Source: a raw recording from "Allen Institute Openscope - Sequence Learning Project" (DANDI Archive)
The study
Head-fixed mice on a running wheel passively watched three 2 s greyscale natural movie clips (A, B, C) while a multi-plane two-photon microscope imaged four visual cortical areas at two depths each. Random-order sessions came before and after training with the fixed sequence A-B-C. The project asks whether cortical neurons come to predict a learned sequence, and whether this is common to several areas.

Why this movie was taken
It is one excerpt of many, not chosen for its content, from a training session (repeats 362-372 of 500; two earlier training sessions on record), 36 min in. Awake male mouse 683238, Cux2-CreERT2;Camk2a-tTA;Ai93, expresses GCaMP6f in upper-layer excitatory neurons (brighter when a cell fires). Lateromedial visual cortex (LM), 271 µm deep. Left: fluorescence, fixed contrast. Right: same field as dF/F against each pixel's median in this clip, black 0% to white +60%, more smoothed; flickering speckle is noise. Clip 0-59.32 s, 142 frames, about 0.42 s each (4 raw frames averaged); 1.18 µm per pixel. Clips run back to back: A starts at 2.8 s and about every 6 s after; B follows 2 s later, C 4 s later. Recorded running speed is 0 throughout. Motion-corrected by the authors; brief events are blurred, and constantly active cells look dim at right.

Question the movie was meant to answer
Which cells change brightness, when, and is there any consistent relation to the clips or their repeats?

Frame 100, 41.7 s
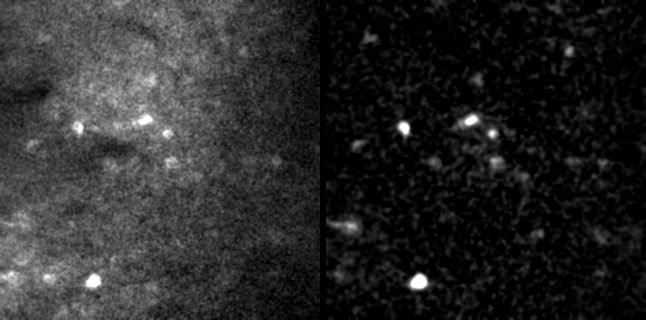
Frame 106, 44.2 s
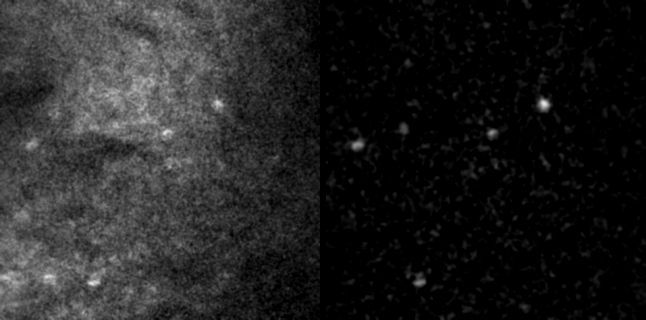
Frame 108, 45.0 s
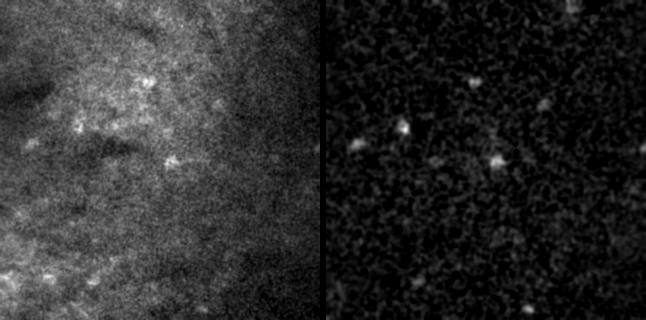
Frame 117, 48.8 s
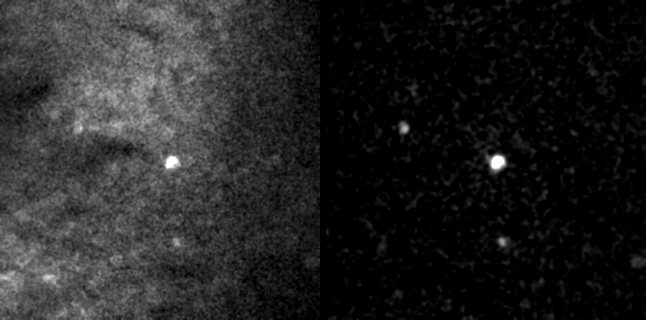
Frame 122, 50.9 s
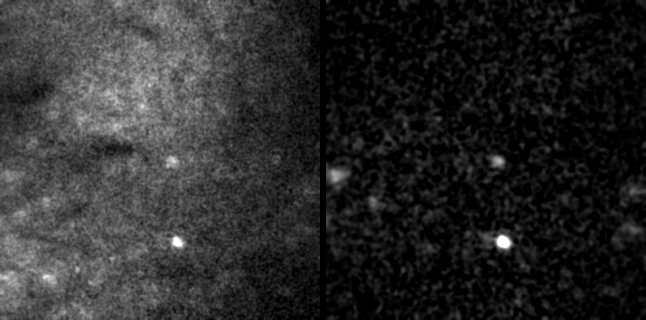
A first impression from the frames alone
A possible new B-phase neuron appears after the switch. Frames: after the switch this soma is raised in each of the four B clips sampled: 41.7-42.1, 47.1-48.0, 53.9 and 59.3 s. In the last two cycles shown it is not evident at 50.5-52.2 or 55.1-58.1 s. The notes treated it mainly as a long bout of 37-44 s and did not score this recurrence. Inference: B drive may become visible once the sustained bout ends, so the population may gain locked cells as it loses others. It is also raised in A at 45.0-45.4 s, so it is not exclusive to B, and four repeats chosen afterwards are weak evidence.

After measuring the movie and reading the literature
Possible B-clip cell appears during population turnover
A visual neuron that was silent for half a minute began brightening near the start of film clip B, during a stretch of several seconds in which 46 of 57 repeatedly active spots in the same field had stopped or were about to start; why is untested, because eye position and arousal were not available.

What cannot be tested comes first: no eye, pupil or whole-session data were available, so neither the cause nor lasting B preference is established.

The first reader saw the left neuron of a close pair brighten in the last four B clips. It does, 4 of 4: three separate onsets at 47.1, 53.4 and 59.3 s, 0.2-0.5 s into B, and one peak inside a bout from 37.0 to 43.7 s. The last is a single truncated frame. After 44 s it also rises in 2 of 3 A clips, more weakly, including one the reader scored as absent, and in 0 of 2 C clips. Statistics for this cell are weak: p 0.03-0.11, uncorrected, and five hits at p<=0.03 among the active cells is about what chance gives. Its repetition is almost as good at a false 5.8 s period.

The idea that a bout hid existing B drive fails: in the five B clips from 4.8 to 28.8 s the cell gave no response. The idea that the population gains cells as it loses others holds in this field. At a 36 s split 46 of 57 repeatedly active ROIs lay on one side, never reached in 500 random shifts, and no such excess occurred in three other movies. Timing within the sequence stopped correlating across the split (0.008, against 0.146 before it). Eight of 27 eligible ROIs, this cell included, repeat at the 6 s period.

It is not a clean switch. The 36-42 s cycle matches neither side, the late pattern rests on one pair of cycles, similarity was already fading earlier, and first and last events spread over 8-10 s.

A focus jump is unlikely but not excluded. Quiet anatomy around 83 cells correlates 0.99, and the pair's somata are seen in one frame. Against that, inactive structure changes slightly near 36 s and sharpness later rises. In-plane shift is at most 0.25 pixel.

My inference is a held gaze shift (about 40%), then an internal state change (about 35%). Published eye tracking, where large movements were mostly brief, counts against the first. Running was recorded as zero.

In the same plane six days later, 0 of 8 B clips gave a response, but the soma is not visible there. Unstable movie responses and turnover are known across weeks and sessions; state dependence is known. What is left is one unreplicated, unusually sharp turnover within a minute, with this cell as a plausible recruit.

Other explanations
1. Internal state or excitability change without eye movement, about 35%. For: long bout, fading amplitude, gains spread over 8 s. Against: ROIs are exchanged, not only scaled. Untested: no pupil data.
2. First reader's idea that B drive was masked by the bout: about 5%. Before the bout the cell was quiet and 0 of 5 B clips at 4.8-28.8 s gave a response. The other half of that inference, cells gained as others are lost, is supported by 46 of 57.
3. Chance timing of a burst tail in one selected cell, about 40% for this cell (overlaps with all causes of turnover). Uncorrected p 0.03-0.11; 5 hits against about 4 expected.
4. Mixed A+B or clip-onset response rather than B: cannot be excluded. A 2 of 3, B 3 of 3, C 0 of 2 after 44 s; vector strength 0.63 at 2.0 s, n=6, p~0.10.
5. Small focus change, about 8%. Against: quiet-frame anatomy around 83 cells correlates 0.991-0.992 (medians for 45 lost, 25 gained, 13 persistent), both somata of the pair are visible in frame 89, and their events interleave (left 34.9 s, right 36.6 s). For: inactive-pixel structure differs slightly across a 34-38 s split (0.005 on a base of 0.92), sharpness rises from about 3.70 to 3.80-3.84 after 46 s, whole-field correlation falls from 0.95 (early-early) to 0.91 (early-late), though late-late is also 0.91, and this cell's anatomy value, 0.965, is just below the gained cells' interquartile range. No known-displacement control was run.
6. Learning-related gain of B coding: untestable in one minute, under 5%.

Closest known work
Nearest: PMC8397750 (Xia 2021; opened in passages). Same: mouse V1 responses to repeated movies are brief episodes with stable timing and unstable gain. Differs: weeks and V1. Left as new: one LM field where 46 of 57 ROIs fell on one side of a split within a minute, a single unreplicated case.
PMC8397766 (Marks & Goard 2021; opened in passages): movie responses drift across sessions. Large eye movements were rare and mostly brief, which counts against a held gaze shift.
PMC9481246 (eLife 2022; opened in passages): similarity of responses to movie repeats depends on behavioural state. Differs: electrophysiology populations, no one-step exchange in the passages read.
PMC8376248 (eLife 2021; opened in passages): only a small proportion of neurons are repeatedly active across sessions from minutes to weeks; some ensembles are transient. Differs: compares sessions.
PMC10849505 (opened in passages): V1 sequence learning over days; individual neurons not tracked.
PMC10619982 (opened in passages): most visual-area neurons are movie-modulated, so clip-locked cells are ordinary.
PMC13278673 (abstract only): models drift with abrupt jumps in subsets of cells.
Searches ran out before eye movement could be searched, so novelty is not fully checked.

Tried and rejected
- Per-cycle phase shuffle: anti-conservative, 35 of 125 ROIs at p<.05; replaced by circular shift and false periods.
- Same cell in the random session: NaN at first, redone. Left maxima 0.04-0.06 in 8 B clips; its largest value, 0.15 at 53.0 s, was in grey. Three nearby somata reached 0.39-0.48, so events can be detected, but this soma is not discernible.
- Inactive-pixel focus test: usable only in the main and AM movies, where the main movie shows a small change; supplemented by quiet-frame anatomy. The right-hand soma had too few qualifying quiet frames to be measured.
- Field-wide clip-onset modulation: about 1%, too small.
- First period scan gave no output, rerun.
- My first version called the turnover a step within about 4 s; the event times in a check do not support that and it is withdrawn.
- Not run: displaced-focus control, eye or pupil data, all 500 repeats, clustered-ROI null, the two PM movies.
- Projection, averaging, excerpt: four-frame averaging limits timing to about 0.4 s and cannot make a 30 s silence. Traces come from the left panel (fixed contrast, gamma inverted), so the clip-median dF/F display is not the cause; ROI positions were picked from the right panel's maximum. The bright end is clipped at 4821 raw units, which may flatten bout peaks. The one-minute excerpt truncates the last B event and could make ordinary intermittency look like appearance; that is untested.

